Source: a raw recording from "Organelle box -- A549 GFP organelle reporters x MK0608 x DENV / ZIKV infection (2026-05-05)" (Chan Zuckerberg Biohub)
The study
Live A549 human lung adenocarcinoma cells, each well carrying one GFP organelle marker and one mCherry virus reporter, were filmed with or without dengue or Zika virus, in MK-0608 (an inhibitor of viral genome replication) or its solvent DMSO.

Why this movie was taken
It is one of 16 fields of well F3, uninfected cells given 30 µM MK-0608; the companion wells are uninfected with DMSO (F2) and Zika-infected with DMSO (F4). Nobody chose it for what it shows. Top left: GFP-TOMM20, mitochondrial outer membrane (maximum projection, perhaps not the full cell depth). Top right: label-free phase, one plane. Bottom left: mCherry pAL17, a Zika translocation sensor; from general knowledge, such sensors are anchored in the endoplasmic reticulum and enter the nucleus once the viral protease cuts them. Bottom right: merge, GFP green, mCherry magenta. Four frames, at 0, 6, 12 and 18 h after the first; drug timing is not stated. 0.353 µm per pixel. Fluorescence has gamma 0.7 and fixed contrast; bright parts can saturate. Bleaching, drift and focus are uncorrected. Cells can move, divide or detach unseen between frames.

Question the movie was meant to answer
Without virus but with the drug, what do the cells, their mitochondria and the reporter's distribution look like over 18 h, and does anything change?

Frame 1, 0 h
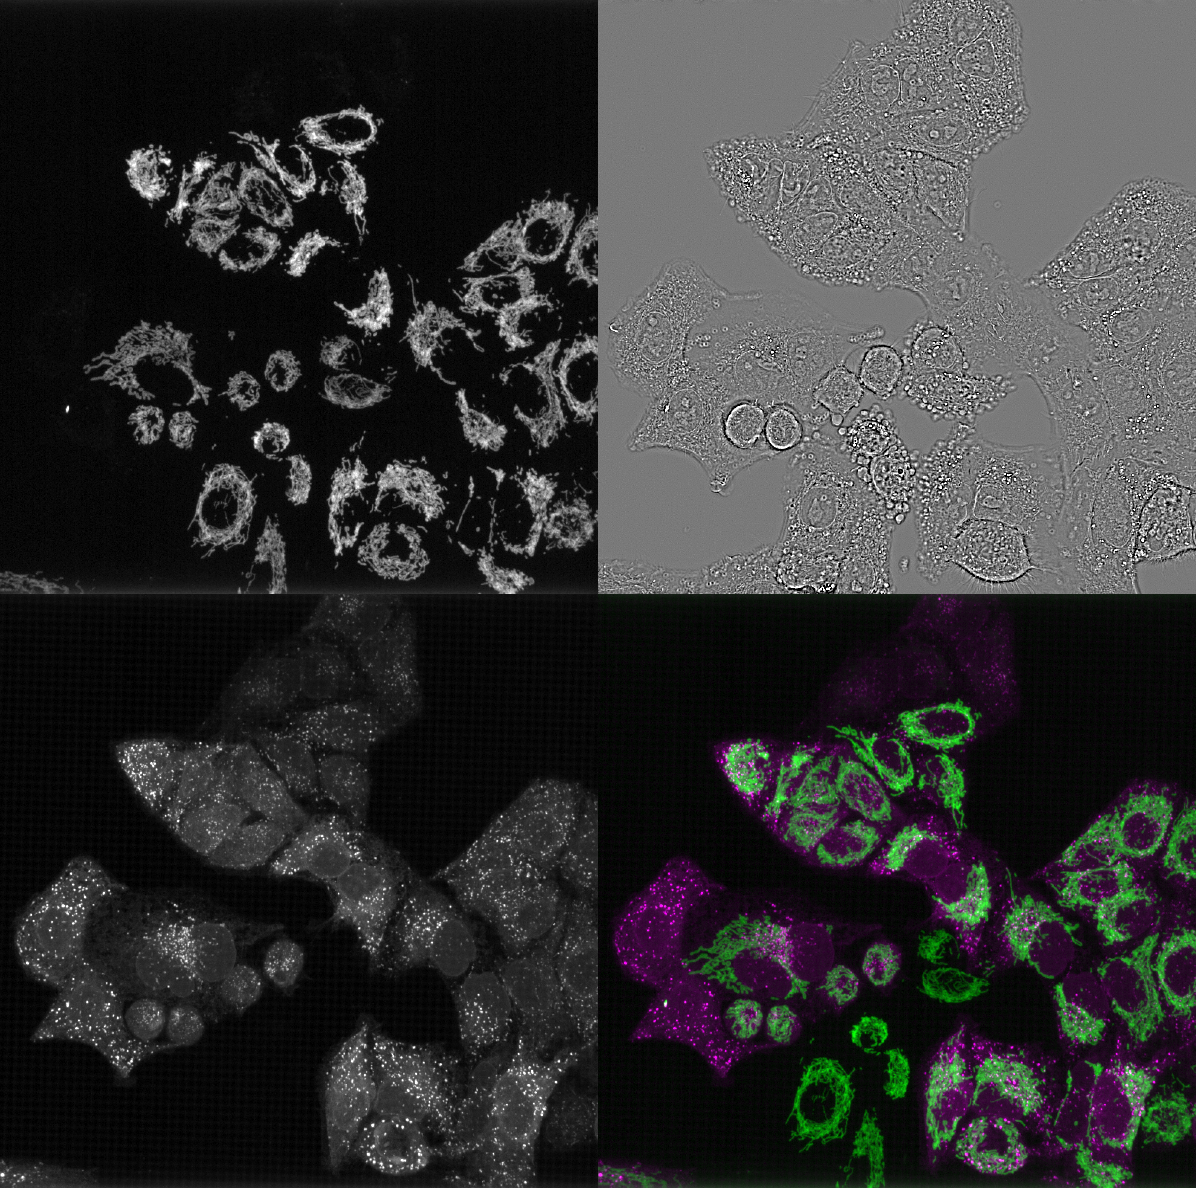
These A549 cells are uninfected, so the movie asks whether MK-0608 alone disturbs them. The drug is 7-deaza-2'-C-methyladenosine, whose triphosphate blocks the flavivirus RNA polymerase (PMC4862633). Some related ribonucleosides also inhibit the mitochondrial RNA polymerase (PMC3499576), which makes mitochondrial shape worth watching. The pAL17 sensor should stay outside the nucleus as long as no Zika protease cuts it.

At this first time point most cells are spread and adherent in islands with open space to grow into. TOMM20 outlines long, threadlike mitochondria wrapped around the nucleus or gathered on one side of it, with little sign of wholesale fragmentation. pAL17 lies in the cytoplasm as a diffuse pool with many bright puncta, possibly aggregates or lysosomal material. Nuclei are faint to moderate discs, some about as bright as their cytoplasm, so baseline nuclear signal is not zero but no nucleus clearly concentrates the sensor. Expression is mosaic: some cells carry only one marker, which limits what each can report. One large, thinly spread cell with dim TOMM20 appears to hold at least two nuclei.

The culture is probably proliferating. In the lower sheet a big cell has rounded up on retraction fibres, with mitochondria pushed into a ring and pAL17 excluded from a central zone about 8 by 6 µm. Dividing cells keep ER and other membranes out of the spindle region in this way (PMC9066052), so it is probably in mitosis. Two adjacent round, refractile cells with similar mitochondria are probably daughters of a recent division, and two more lie nearby. A heavily blebbed or vesicle-covered pair beside them, lacking pAL17, may be stressed. With drug timing unknown, this is a reference point rather than a pre-drug baseline.

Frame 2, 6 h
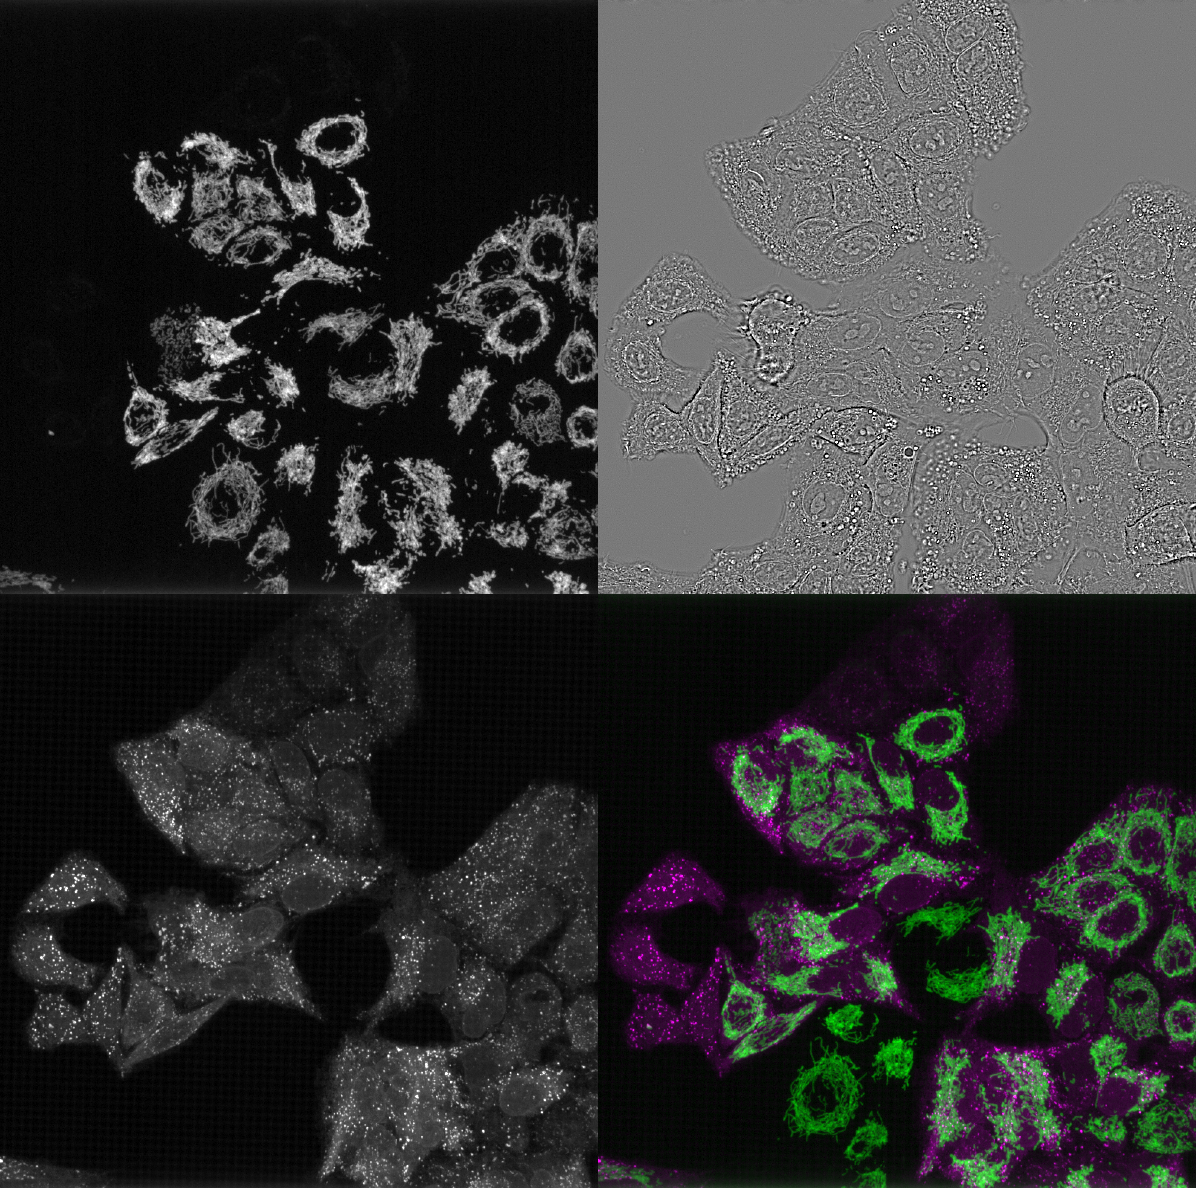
The culture is still dividing and rearranging. Where the two adjacent round cells sat, two flat, elongated cells now lie side by side with stretched, threadlike mitochondria, supporting the reading that they were daughters re-adhering after division. The nearby rounded pair has probably spread too, and flat cells now occupy the site of the large rounded cell in the lower sheet. The blebbed pAL17-negative cells now look flatter and smoother, with intact mitochondria, so their blebbing was reversible. Respreading after division could explain it, and so could passing stress.

The large, apparently multinucleate cell of the neighbouring island seems to have pulled in, leaving a gap and a refractile, two-lobed body with dim, short mitochondria. This could be mitotic rounding, when mitochondria normally fragment, or retraction of a failing cell.

A second cell, within the right-hand island, gives the clearer picture of mitosis. It is round on retraction fibres, its TOMM20 threads are short and dim, and a textured bar crosses its middle in phase, where pAL17 is excluded from a strip about 7 by 3.5 µm. That fits chromosomes gathered on a metaphase plate, although no DNA marker confirms it.

Elsewhere TOMM20 still marks threadlike networks, and pAL17 remains cytoplasmic and punctate without clear nuclear accumulation, so neither shows a general response to the drug.

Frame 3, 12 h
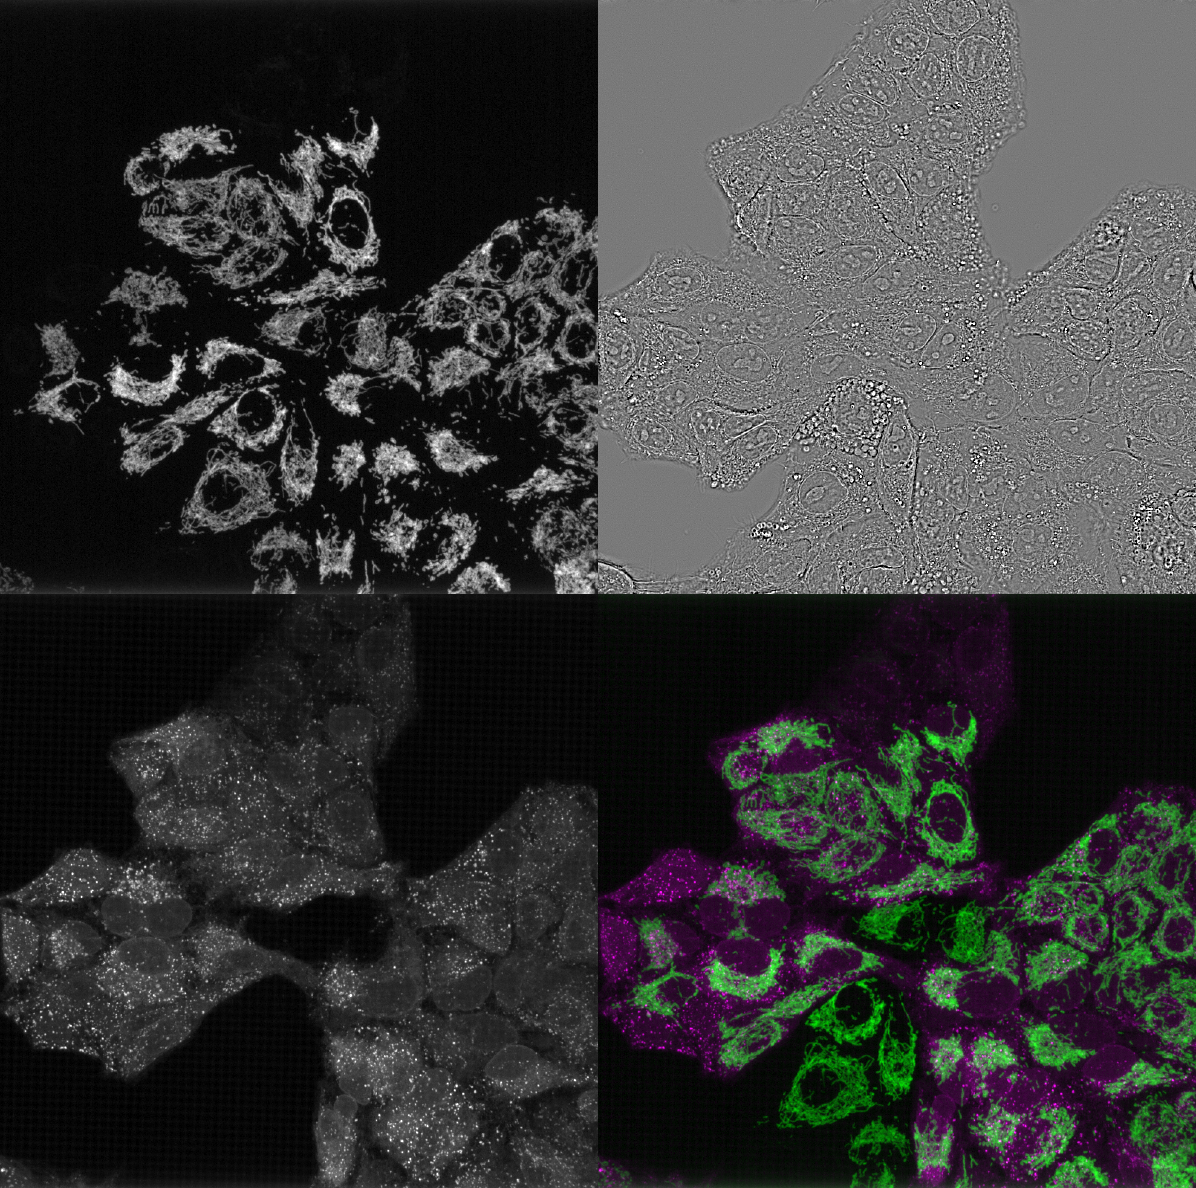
The cells keep spreading and joining into a more continuous sheet. Flat cells now fill the hole in the left-hand island and the smaller opening below centre, so adhesion and motility persist under MK-0608.

The refractile body with dim, short mitochondria is gone. In about its place lie two large, closely paired nuclei beside one dim mass of mostly short mitochondria, which suggests the same cell or its progeny. A dying cell is therefore less likely. The pair does not prove division, however, because the dim cell there at 0 h already seemed to hold at least two nuclei. It may have retracted and respread, failed to complete cytokinesis, or divided into daughters still in contact. The metaphase-like cell of the right-hand island is also no longer visible, and compact flat cells surround its place, as expected after division, though daughters cannot be assigned.

Refractile blebs or vesicles now cover a pAL17-negative cell at the sheet's lower-left margin. By position and missing sensor it is probably one of the pair that was blebbed at 0 h and smoother at 6 h. With no rounding seen in between, a recurrent vesicle-covered state, perhaps stress or vacuoles, fits better than respreading after a new division. Its perinuclear mitochondrial network is intact, so it is not obviously dying. Another raised, vesicle-rich region has appeared at lower right.

pAL17 stays mainly cytoplasmic and punctate. Some nuclei match their cytoplasm, as before, and a faint rim around one fits ER/nuclear-envelope anchoring. There is still no culture-wide mitochondrial fragmentation or nuclear translocation.

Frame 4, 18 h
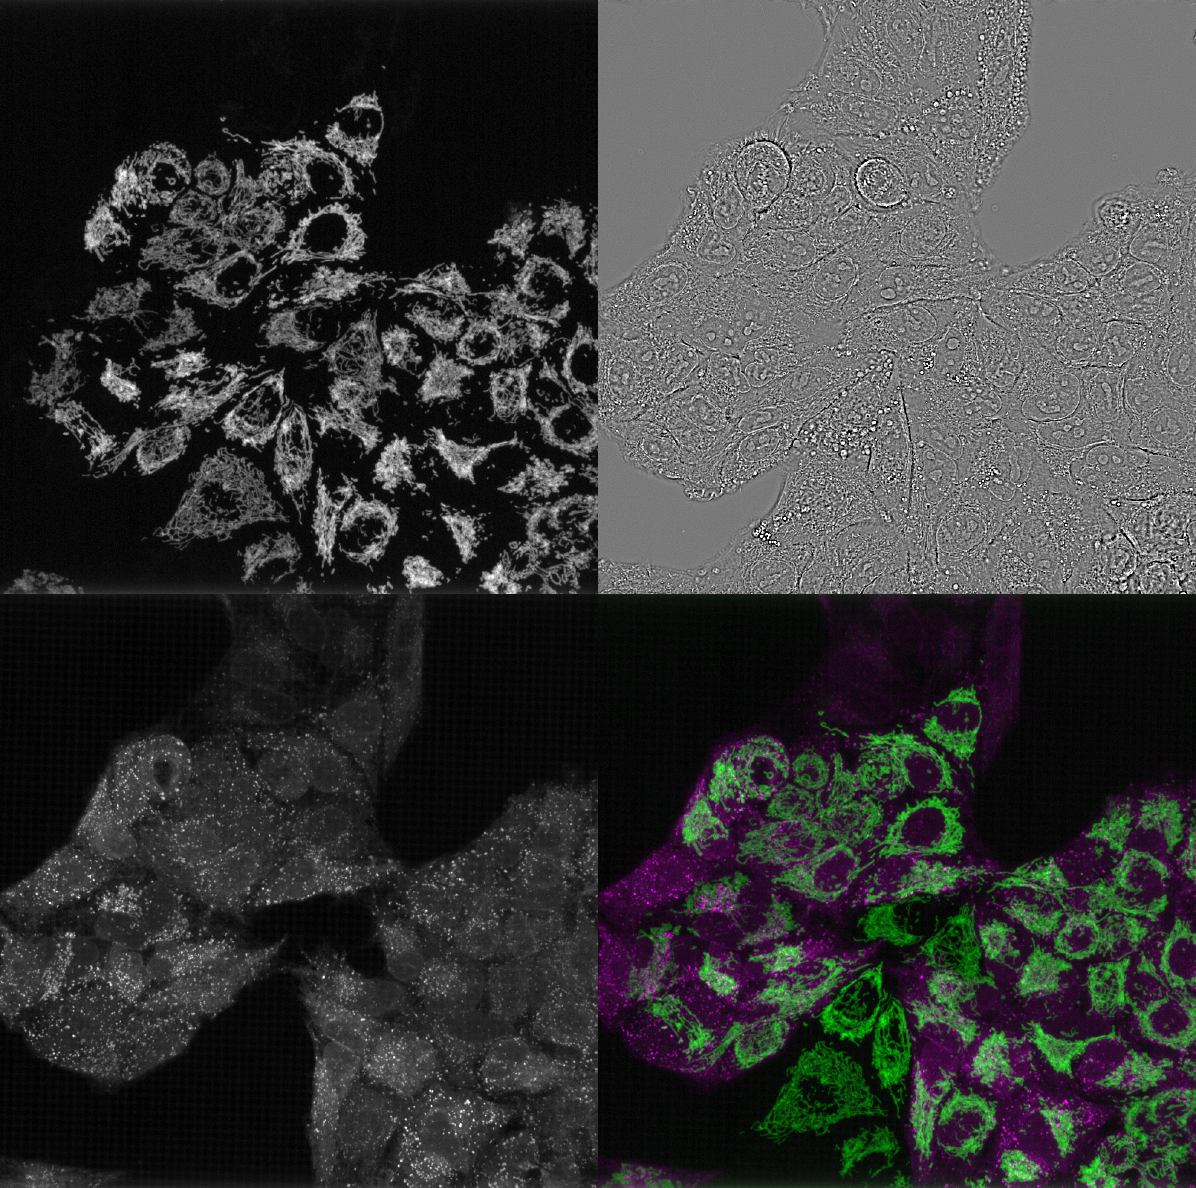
The uninfected cells keep closing ranks under MK-0608. They fill much of the notch between the upper and left-hand islands, and the lower sheet advances into the bay at its lower left, whose open area falls from about 1,600 to 1,350 µm². A large pAL17-negative cell there has flattened, and its TOMM20 threads open into a wider network that now crosses over the nucleus.

Two cells in the upper island now look round and refractile. The one at the margin stands on retraction fibres, with mitochondria wrapped around a zone of about 9 by 6 µm that excludes pAL17, and phase shows a textured bar there. This matches the rounded cell seen at 6 h in the right-hand island, so a mitotic cell with membranes cleared from spindle and chromosomes is the likeliest reading; a vacuole is less likely but one frame cannot exclude it. The inner one has diffuse pAL17 without such a zone. Short and curved mitochondria overlie it, some perhaps a neighbour's, and it may be entering or leaving mitosis.

The vesicle-covered cell at the former lower-left margin has flattened and elongated and keeps threadlike mitochondria, so it survived. Many vesicles persist, and some may be intracellular vacuoles. The dim TOMM20 network by the paired nuclei now lies in two patches, so these may be two cells after all.

Across 18 h, mitochondria remain mostly tubular and pAL17 cytoplasmic and punctate, with no general nuclear accumulation, as expected without viral protease. Subtle drug effects would need the DMSO well for comparison.

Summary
Uninfected A549 cells stayed adherent, motile and apparently proliferative in MK-0608 for 18 h. At 0 h they formed islands with open space between them. Two adjacent round cells, probably new daughters, had become two flat, elongated cells by 6 h. Single cells rounded on retraction fibres at 0, 6 and 18 h, each with a central zone free of pAL17 and ringed by mitochondria, which fits mitosis; those seen at 0 and 6 h were replaced by flat cells in the next frame, although no division was caught. A large, apparently multinucleate cell also drew in at 6 h, and paired nuclei lay in about its place at 12 h, so it need not have divided. Cell-free area fell from about 33% to 24% of the field as cells filled holes within the sheet and advanced into its bays.

TOMM20 reports outer-membrane shape, and it showed mostly tubular networks around or beside nuclei at every time. pAL17, probably anchored in the ER, should release its nuclear-going part only when a Zika protease cuts it. It stayed mainly cytoplasmic and punctate, as expected without virus. MK-0608 targets the viral polymerase, which these cells lack, so only off-target effects could appear.

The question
This movie answers the question for the visible features. In all four frames most cells are spread, mitochondria are mainly threadlike, and pAL17 shows no general nuclear accumulation. The sensor does work: in a Zika-infected DMSO field, nuclei brightened until the brightest smooth pAL17 regions rose from about 3 to 7 times the typical cell level by 18 h, while here they stayed near 2.5. Some nuclei match their cytoplasm from 0 h onward, so this background should not be scored as cleavage. What changes is cell arrangement, with rounding, respreading and sheet expansion. Two uninfected DMSO fields also expanded (cell-free area 45 to 29% and 43 to 22%), contained cells with similarly threadlike mitochondria and kept pAL17 out of nuclei; one had rounded cells too. I saw no clear death or culture-wide mitochondrial fragmentation, and nothing that sets the drug apart from its solvent. Whether MK-0608 subtly alters growth, respiration or reporter level cannot be judged from a few fields of one well per condition, with drug timing unknown.

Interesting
1. Vesicles cover a pAL17-negative pair at 0 h, fade by 6 h and cover what is probably one of the same cells at 12 h. The state therefore seems to come and go in cells that survive. Vesicle-covered cells also occur in DMSO, so the drug is not needed. Some there lack pAL17, but in other fields vesicle-rich cells carry it, so a link with sensor loss is doubtful. Test: follow such cells every few minutes with membrane and lysosome dyes.

2. The brightest pAL17 puncta dim by about 40% from 0 to 18 h and become slightly finer, while their number per cell area and the diffuse pool hold steady. The same trend appears in two other drug-treated fields (about 25%) and two DMSO fields (about 23 and 55%), so it is probably not a drug effect. Bleaching of the whole channel alone should also dim the diffuse pool; turnover, dilution, focus or flattening remain possible. Test: vary exposure, and co-stain LAMP1 and an ER marker to learn whether puncta are lysosomal or aggregates.

3. Rounded cells at 0, 6 and 18 h hold a zone 7–9 µm long that excludes pAL17, with mitochondria around it and, at 6 and 18 h, a textured bar in phase. Dividing cells clear ER and organelles from the spindle region (PMC9066052), so an uncut sensor may mark mitosis by its absence. I am fairly confident, though a vacuole cannot be excluded in single frames. Test: frequent 3D imaging with a live DNA dye.

